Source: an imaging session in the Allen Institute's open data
# Two ways to take the same drop of water: upper motor cortex during single-neuron conditioning

A mouse can collect a reward in two ways. It can already be licking when the water comes, or it can let the spout arrive, pause, and get water on its first lick. In this session one excitatory neuron in primary motor cortex told the two apart. It promptly fired a burst lasting several seconds after 30 of the 36 rewards taken on a first lick, and after none of the 13 that came while the tongue was already working. The cause may be physical, because a pause also let the spout creep closer.

That cell was a bystander. The experiment was meant to train a different neuron, whose activity moved the spout and which showed no lasting gain in thirteen minutes. The strongest organising event among the recorded cells was drinking, which recruited two of them and halved the rate of calcium transients in the rest. Because the mouse was often slow to collect its water, the session separates two moments that usually coincide: reaching the goal and consuming the reward.

## The circuit and the task

Layer 2/3 of motor cortex is a recurrent network of excitatory and inhibitory cells. It combines input from sensory cortex, frontal cortex and thalamus, and drives the deeper neurons that project to the brainstem and spinal cord. A brain-computer interface gives one of its cells a new output and asks whether reward can reshape that cell's firing. In a version of this task with a 10 s time limit, mice raised the conditioned neuron's response 2.2-fold on average within 40 trials while most neighbours changed little (Daie and colleagues, bioRxiv, 2026).

Here, 21 cells chosen by the experimenter were imaged 125 µm below the surface, near the top of layer 2/3, in a seven-month-old female. Her excitatory neurons carried the calcium indicator GCaMP6m. Activity is given as ΔF/F, the percentage rise in fluorescence above a cell's slowly changing baseline. It reports bursts of spikes and outlasts them.

Each of the 52 trials began with a tone and the withdrawal of the spout. The conditioned neuron then stepped the spout forward, faster when the cell was brighter. After 6 mm of travel, the next lick released water. Step rate followed this neuron closely (correlation 0.92, against at most 0.22 for any other cell), with a delay of about 0.12 s.

The rules were lenient. There was effectively no time limit on the journey, and trials 6 to 27 began with a free drop on the withdrawn spout. From trial 17 the neuron had to fall quiet before the next trial could start. During trial 20 the experimenter lowered the activity threshold and raised the gain by 36%. The spout arrived on all 52 trials and the mouse collected 49 rewards. She waited a median of 0.7 s after arrival, but more than 2 s on 16 rewarded trials. Her training history is not available.

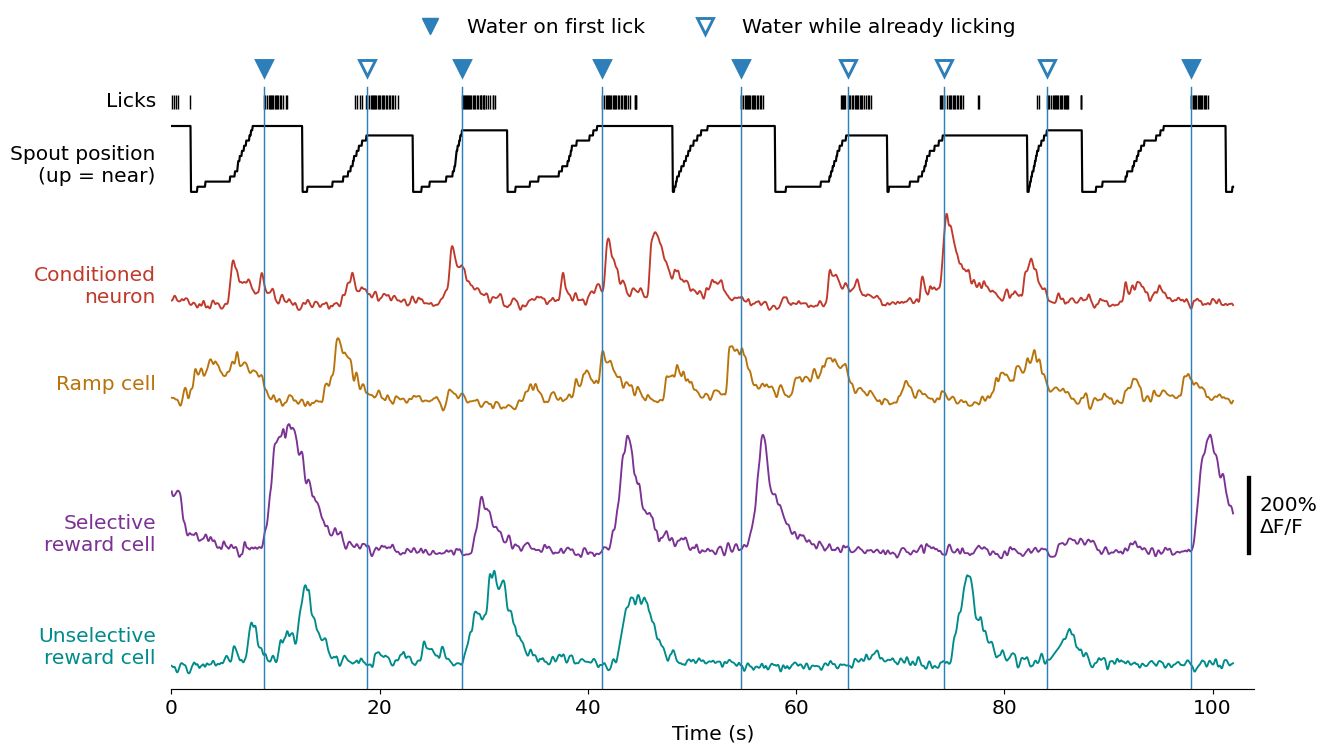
The figure shows nine consecutive trials late in the session. The conditioned neuron brings the spout in, and a neighbour, the ramp cell, is active during the approach. Two reward cells take over once water flows. The selective one bursts after the filled triangles and skips the open ones.

## What the cells did

### 1. One cell's reward response depends on how the water is taken

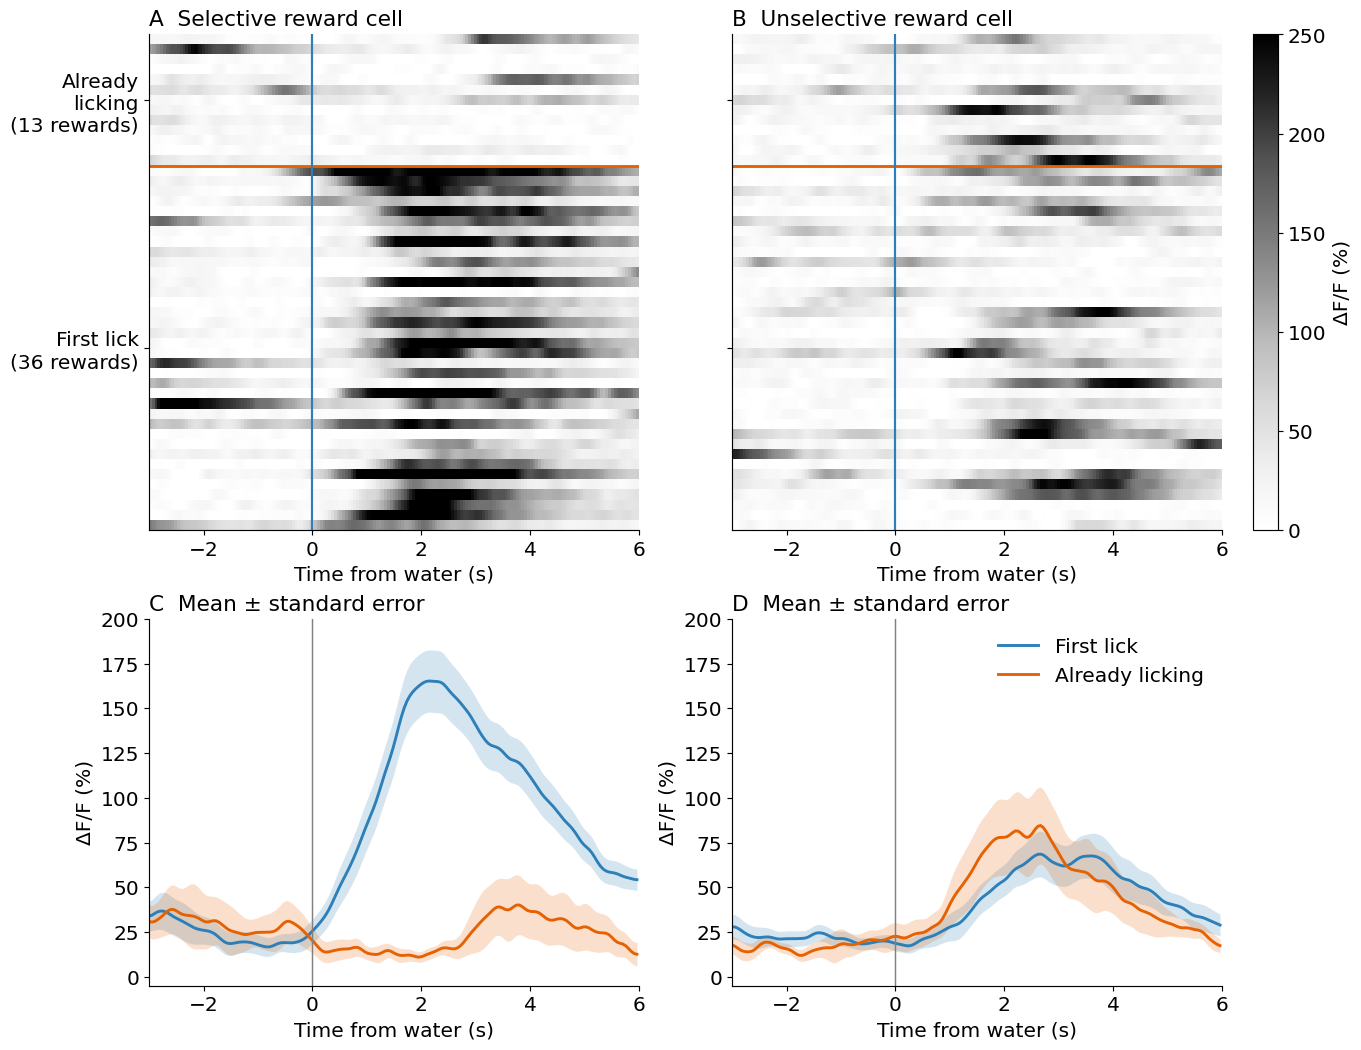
Each row in the upper panels is one reward. A reward counts as a first lick if the spout had not been touched in the preceding 2 s; licks that missed it went unrecorded. Between 1 and 3 s after such rewards, the selective cell's median ΔF/F was 127%. When the mouse was already licking it was 11% (p = 0.00002), although three of those rewards were followed by a later burst. A response here means an average above 50% in that window. Bursts tied to reward began a median of 0.8 s after the water, and the average response peaked at 2.3 s.

The distinction was not predicted, but it is sturdy. It held separately in odd and even trials, in both halves of the session, and with and without free drops. It was not fatigue from a recent burst: among trials on which the cell had been quiet for the preceding 8 s, the medians were 177% and 3%. The mouse drank at the same pace either way, about 15 licks in the first two seconds. Measured brain motion was unrelated to the size of the response (rank correlation 0.05).

One reading is surprise: a mouse that licks in advance expects water, and a predicted reward should evoke less. Motor cortex is known to carry outcome signals, although one described in monkeys marked missing rewards regardless of expectation (Ramkumar and colleagues, PLoS One, 2016). But on seven of the 13 early-licking trials the opening lick probably met a free drop, and that evoked no burst either.

A physical reading fits better, although expectation and spout distance cannot be fully separated. While the mouse paused, the spout could creep 1 mm further to its end stop. It had reached that stop for 32 of the 36 first-lick rewards and for none of the other 13. Nearness alone was not enough: on long waits the spout sat there for about 3 s with the cell at a median of 5% ΔF/F. Contacts were also less regular on first-lick trials, and nine of those that released water lasted over three times as long as a normal lick. The cell may follow an adjustment of face or paws made when drinking from a very close spout.

### 2. The same bursts occur with no reward, and a second reward cell follows different rules

The selective cell produced 41 large bursts during the task, typically lasting about 5.5 s. Twenty-six began around or just after a reward. Twelve began well away from any earned reward, nine of them with no recorded lick within a second and seven with the spout still far off. These unprompted bursts were as large as the rewarded ones, with median peaks of 223% and 217%. Neither water nor a nearby spout is needed to drive this cell fully, which counts against a pure reward signal.

The unselective reward cell peaked slightly later, 2.7 s after water. It responded to 21 of the 49 rewards, including 6 of the 13 that came during licking and 15 of the 36 that came on a first lick. The two cells look alike on average, yet the size of one's response said nothing about the other's (rank correlation −0.04).

A single broadcast reward signal should make the two cells wax and wane together. More probably each has its own input. My guess is that each accompanies a different act, such as wiping the face or shifting posture, which drinking makes likely but which also occurs at other times. Movement-related activity is known to be widespread in the mouse brain and strongest near motor structures (Wang and colleagues, Nature Neuroscience, 2025).

### 3. Drinking quiets much of the local population

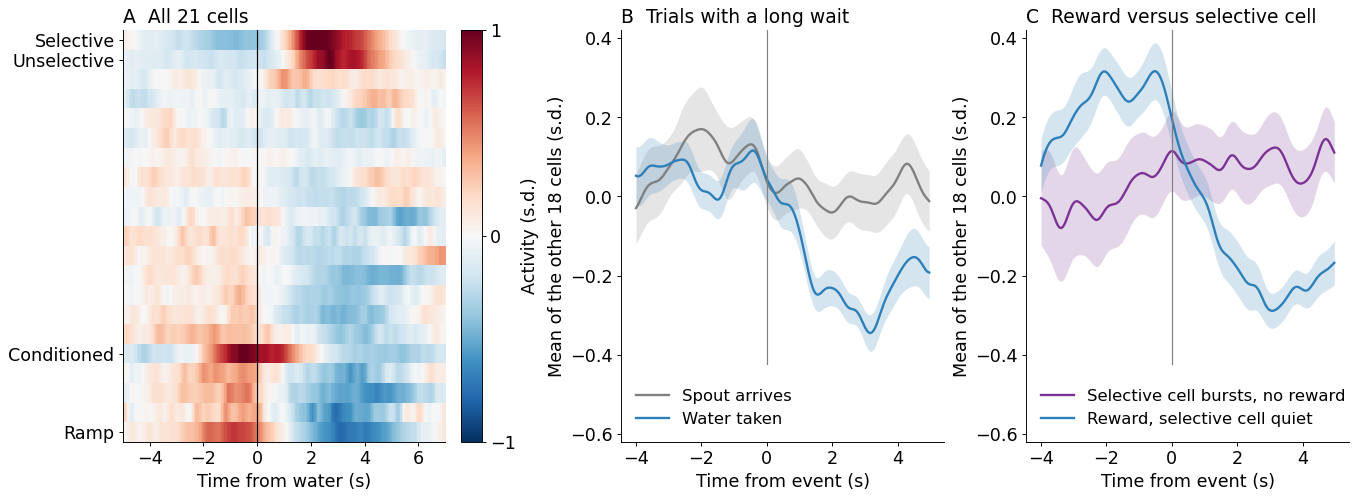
Panel A shows the broader pattern, with each cell scaled by its own standard deviation. Twelve of the 21 cells dimmed significantly after reward, and only the two reward cells brightened. The pattern across cells repeated between alternate rewards (correlation 0.87). Leaving aside the reward cells and the conditioned neuron, whose fall is built into the task, the average of the other 18 fell after 45 of the 49 rewards and was lowest at 3 s.

The ramp cell was the clearest case. Its irregular bursts averaged into a climb that was half complete about 3 s before the spout arrived, stood at 63% ΔF/F just before water and dropped to 9% three seconds afterwards. It began 16 calcium transients in the 2.5 s before rewards and none in an equal window during drinking.

Some of the dimming probably belongs to the surrounding mesh of axons and dendrites, to blood volume or to unmeasured vertical brain movement. An almost silent cell also dimmed, by 8 percentage points. With its signal subtracted as a severe background correction, only two or three cells still fell significantly, including the ramp cell and the conditioned neuron. Twelve is therefore a generous count.

Sharp calcium transients are much less sensitive to slow background changes, and they confirm a real fall. Across the 18 cells their rate went from 2.4 to 1.1 per cell per minute (p = 0.001). Without the two busiest cells it still fell, from 1.7 to 1.0. Allowing for sideways brain motion left the same twelve cells suppressed.

Two mechanisms are plausible. Inhibitory neurons could be recruited during consumption, or the excitation that accompanies fidgeting and waiting could be withdrawn when the mouse settles to drink. Only excitatory cells were labelled, so either could be at work.

### 4. The quiet period waits for drinking and does not need the selective cell

The 16 long waits show what triggers the change (panel B). The 18 cells produced 3.1 transients per cell per minute while the spout travelled and 2.6 while it sat within reach. Their rate dropped to 0.8 only once the mouse drank. Arrival completed the task, but it barely registered in this population. Nor was the fall caused by the spout's next withdrawal, since it was just as deep on the 17 trials when the spout stayed for more than 5 s. The trigger could be either water or licking itself, because even early licking led the reward by a median of only 0.9 s.

The selective cell might seem to be the cause, exciting interneurons that silence its neighbours. Panel C argues against this. Its 12 bursts away from reward left the population unchanged (+0.07 standard deviations). Rewards that it ignored still lowered the population by 0.51 standard deviations, against 0.34 when it responded. The burst and the quiet period are separable, and probably driven by different inputs.

The population also differed before the two kinds of reward. In the last 2.5 s it stood 0.35 standard deviations above its mean when the mouse licked early, against 0.07 when she did not (p = 0.0003). Greater arousal or the effort of reaching for a distant spout could explain this. The image was also less stable at those moments, so the difference is less secure than the fall after reward.

### 5. The conditioned neuron shows no lasting gain

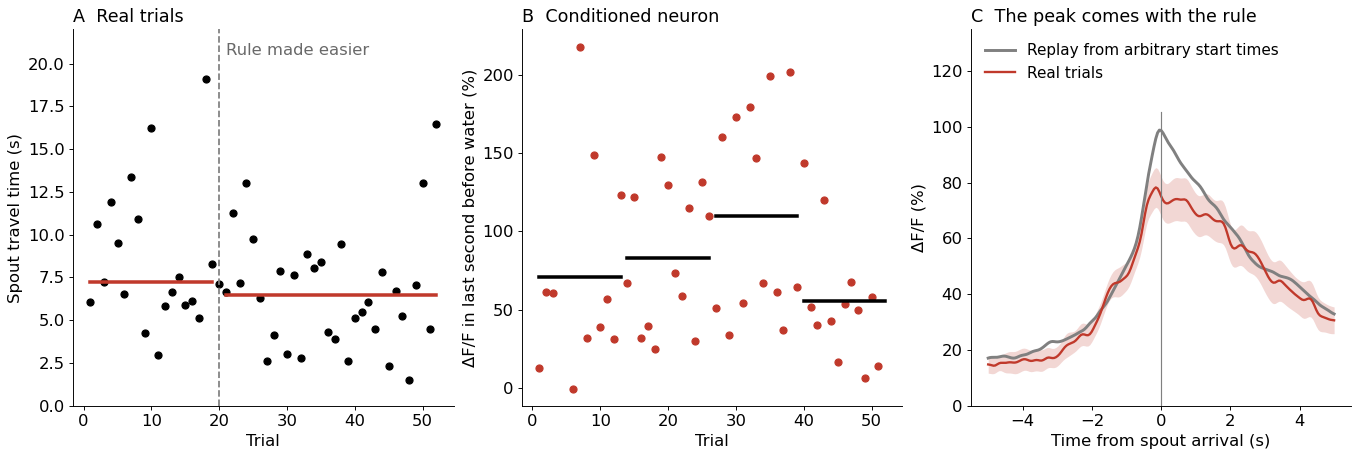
The median journey took 7.2 s before the rule was eased and 6.5 s afterwards (red bars in panel A, p = 0.11). Replaying the neuron's recorded activity through the spout's control rule reproduces real journey times with a median error of 0.4 s, so early and late trials can be compared under one fixed rule. Under the easier rule they would have taken 5.9 and 6.1 s. Under the original rule they would have taken 7.0 and 9.1 s. Neither comparison shows improvement. The neuron produced 7.1 transients per minute before the change and 7.7 after it.

One measure resembles learning. Activity in the last second before water averaged 71%, 83%, 110% and 55% across the four quarters of the session (black bars in panel B). Over the first 40 trials, the span used in the published study, the rise was nominally significant (rank correlation 0.35, p = 0.03). But this measure depends on when the mouse chose to lick, and includes firing after arrival, which earned nothing. Over the same trials there was no rise in the second before arrival, and no significant rise in whole-trial activity (0.21, p = 0.2). The cell's resting fluorescence changed by only about 3%.

One possible reason for the lack of gain is that little was demanded of the neuron. Its existing activity always delivered the spout eventually, so firing more saved only a few seconds.

### 6. The conditioned neuron does not answer the cue promptly

Averaged around spout arrival, the conditioned neuron appears to build purposefully towards its goal. Panel C shows that the rule itself produces this shape. Journeys replayed from arbitrary moments end on a similar or larger peak, because a burst is what finishes a journey. They are also no slower, taking a median of 6.0 s against 6.6 s from the real cues. Starting the replays only when the cell was quiet, as it usually was at the cue, gave 6.7 s.

The neuron had no detectable response to the tone, but it loosely followed the rhythm of the trial. It began 8 transients in the first 3 s after cues and 27 in the next 3 s, where the rule alone predicts about 14 and 17. The other cells also grew busy at 3 to 6 s, so this may be a general rebound after drinking. A typical large burst supplied enough drive for 2.7 journeys, so most of it spilled over after arrival. Journeys therefore took up 51% of the session but received only 27% of the neuron's drive.

On long waits the neuron averaged 81% ΔF/F in the 2 s before the mouse finally licked, against 59% with waiting times shuffled between trials (p = 0.01). Five of the 16 trials carried this effect. My guess is that the cell takes part in orienting to the spout or preparing to move. The approaching spout might then excite the cell that moves it, a feedback loop that a replay cannot detect.

### 7. The conditioned neuron has no recorded partner, while two other cells fire as a pair

If the mouse had moved the spout by rousing the whole area, the conditioned neuron should have risen and fallen with its neighbours. Its correlations with them ranged only from −0.18 to 0.15. Together, the other 20 cells predicted 1% of its variance in held-out stretches of the recording. Its bursts therefore owe little to general arousal or shared background fluorescence. Seven other cells were just as independent, and any could have partners among the many not sampled.

The typical pair of cells had a correlation of 0.02, but one pair reached 0.55, and this stayed at 0.54 after average responses to cues, rewards and licks were removed. Twelve of one partner's 22 transients fell within a second of a transient in the other, where chance gives two. They are unlikely to be one cell recorded twice, because they shared no frame-to-frame noise and each had large events alone.

The partnership belonged mainly to the start of the trial. About three quarters of the joint events came within 5 s of the tone and the spout's withdrawal, a window covering a third of the session. Beyond 8 s the correlation was only 0.18. Yet the two cells responded promptly to only 9 and 7 of the 51 starts examined. A shared input that arrives on occasional trials, or membership of a small recurrent group, would explain why they tend to be recruited together.

## What this session adds

In this mouse, the recorded cells alternated between two conditions. During approach and waiting, they fired largely independently, and one of them happened to move the spout. During drinking, much of that activity stopped and two other cells became active, each under its own conditions. The switch came with consumption, even when the goal had been reached seconds earlier.

This suggests, without demonstrating, a reason why conditioning can stall. Reward-driven plasticity is generally thought to depend on a short-lived trace left in recently active synapses. Here water sometimes followed the decisive burst by several seconds, and on many trials a free drop came regardless of activity. Both would blur the link between the neuron and its reward.

These are 21 hand-picked cells in one animal, with no record of pupil, face or limbs, so the fractions should not be taken as typical of the layer. Holding the spout at a fixed distance while filming the mouse would show whether the selective cell responds to an unexpected reward or to what the animal does when the spout is very close.

